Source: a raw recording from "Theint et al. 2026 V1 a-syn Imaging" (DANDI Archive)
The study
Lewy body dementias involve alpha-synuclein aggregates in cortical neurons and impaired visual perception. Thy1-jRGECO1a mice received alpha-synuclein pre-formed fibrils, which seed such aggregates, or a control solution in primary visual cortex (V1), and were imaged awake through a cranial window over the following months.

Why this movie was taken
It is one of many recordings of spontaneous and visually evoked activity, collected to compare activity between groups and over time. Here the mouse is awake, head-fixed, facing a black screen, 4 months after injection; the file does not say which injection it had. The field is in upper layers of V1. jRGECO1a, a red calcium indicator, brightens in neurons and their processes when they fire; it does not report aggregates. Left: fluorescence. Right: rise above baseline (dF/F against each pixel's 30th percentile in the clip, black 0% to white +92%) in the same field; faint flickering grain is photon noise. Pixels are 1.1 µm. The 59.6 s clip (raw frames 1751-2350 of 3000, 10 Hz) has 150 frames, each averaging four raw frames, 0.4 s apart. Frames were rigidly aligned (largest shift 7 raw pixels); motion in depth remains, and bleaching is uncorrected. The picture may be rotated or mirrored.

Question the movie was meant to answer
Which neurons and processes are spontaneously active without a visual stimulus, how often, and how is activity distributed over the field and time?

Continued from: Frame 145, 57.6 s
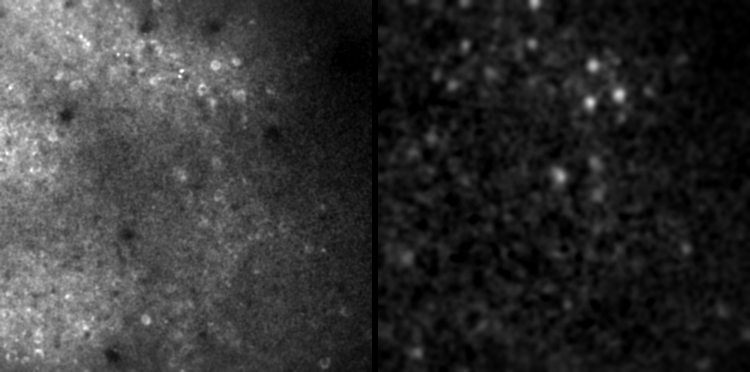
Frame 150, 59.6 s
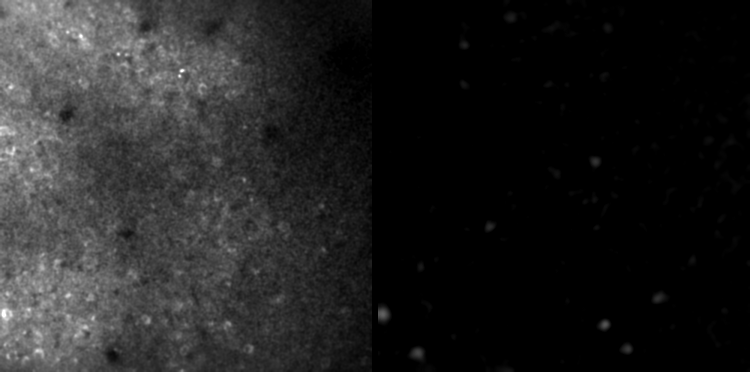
The upper-field cluster disbands and the clip ends in near silence, as the mild drive of 57.6 s probably lapses. By 58.0 s the three clustered somata have weakened or faded while a soma just above the central one flares and stays the strongest source to 58.4 s. Neuropil calcium falls progressively, lingering mainly in the upper field at 58.4 s, then reaches its lowest level of the clip at 58.8 s, when no soma stands out. Puncta, vessels and somatic rings remain sharp, so this is a real lull; uncorrected bleaching, about 5% over the clip, deepens it slightly.

By 59.6 s a few lower-field and bright-edge somata are weakly raised, so firing is just beginning to return.

Overall, small, changing sets of neurons fire, many only once and some repeatedly, on top of brief shared neuropil rises. The rises at 2.8, 10.4 and 36.0 s were the largest and recruited many somata; others recruited few. Frame averaging makes exact spike rates unreliable, and nothing here identifies a synuclein effect.

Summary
Excitatory neurons in upper V1 receive recurrent and long-range input through the neuropil. When they spike, calcium enters and jRGECO1a brightens, then fades as calcium is cleared, halving in about 0.11-0.18 s in such mice [PMC6181368]. In this awake mouse, small sets of neurons mostly burst in turn, on top of brief shared neuropil rises. The largest came at 2.8, 36.0 and 10.4 s (about 33%, 27% and 23% above baseline), each with around ten or more strong somata; cells did not peak together. Smaller rises followed at 12.0, 34.0, 48.4-49.6, 50.8, 52.0 and 53.6 s, with a longer one at 41.2-42.4 s; others were regional (18.0, 24.0 and 31.6 s, mainly bright side; 57.6 s, upper field first). One lower-field neuron stayed active from 31.6 to about 40 s. Lulls with neuropil below baseline came at 4.4, 16.0, 20.8-21.2, 37.6-38.0 and 58.8 s. The drive is probably recurrent or arousal-related, but neither was measured. Fixed puncta and vessel outlines stayed nearly constant through these rises and lulls, so they are probably real rather than changes of focus; small depth changes cannot be excluded, and bleaching of about 5% slightly deepens the late quiet.

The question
Partly. About 150 soma-sized sources are clearly active at least once without a changing visual stimulus, a little over half of them in only one episode and the rest in two or more. A typical frame has about three strong sources, and one frame in ten has eight or more. Some cells recur: a dimmer-side neuron at 2.8, 5.2, 14.0, 36.0, 48.4 and 53.6 s, a lower-field neuron at 2.8, 8.8-11.2, 18.0, 41.2 and 50.0 s, and an upper-field chain member at 10.4-15.2 and 57.2 s. Activity is uneven: it shifts between upper-field (10.4, 57.6 s), lower bright-side (24.0, 36.4 s) and scattered neurons (0.0 s), and more sources are found on the bright side, partly because the dim side is poorly sampled. Single processes are seen only tentatively (5.2, 23.2, 26.4 and 33.6 s). Spike rates are not answered, because 0.4 s averaging merges spikes and brief or weak bursts are missed. The movie cannot show any effect of synuclein.

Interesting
First, neuropil calcium sometimes rises while few somata respond (27.2, 34.0, 53.6 s), whereas a rise of similar size at 52.0 s comes with about ten. In mouse V1, stimulus-independent neuropil changes are coherent across the cortical surface [PMC5519560], and Thy1-jRGECO1a lines typically label layer 5 more strongly than layer 2/3 [PMC6181368]. These rises may therefore be partly in dendrites of deeper cells and in incoming axons, or inhibition may limit local firing. I am moderately unsure; volumetric imaging with a calcium-insensitive reference label, plus pupil and running records, would test this.

Second, the lower-field neuron stayed raised for about eight seconds (31.6-40.0 s) through falls in neuropil calcium, weakening only in the lull near 38 s. This could mean sustained spiking, selective input or slow calcium clearance. Prolonged elevation is fairly certain; its cause is not. Targeted cell-attached recording with faster imaging would separate spiking from impaired clearance.

Third, many bright puncta stay nearly constant as neurons flare (0.0-59.6 s). jRGECO1a is known to accumulate, unresponsive, in lysosomes in mouse cortex [PMC4846379], including in Thy1-jRGECO1a lines [PMC6181368], so these are probably lysosomal indicator, though autofluorescent lipofuscin is possible. They are not evidence of aggregates. Confidence is moderate; spectral imaging and post-mortem LAMP1 and phospho-synuclein staining of the same field could identify them.

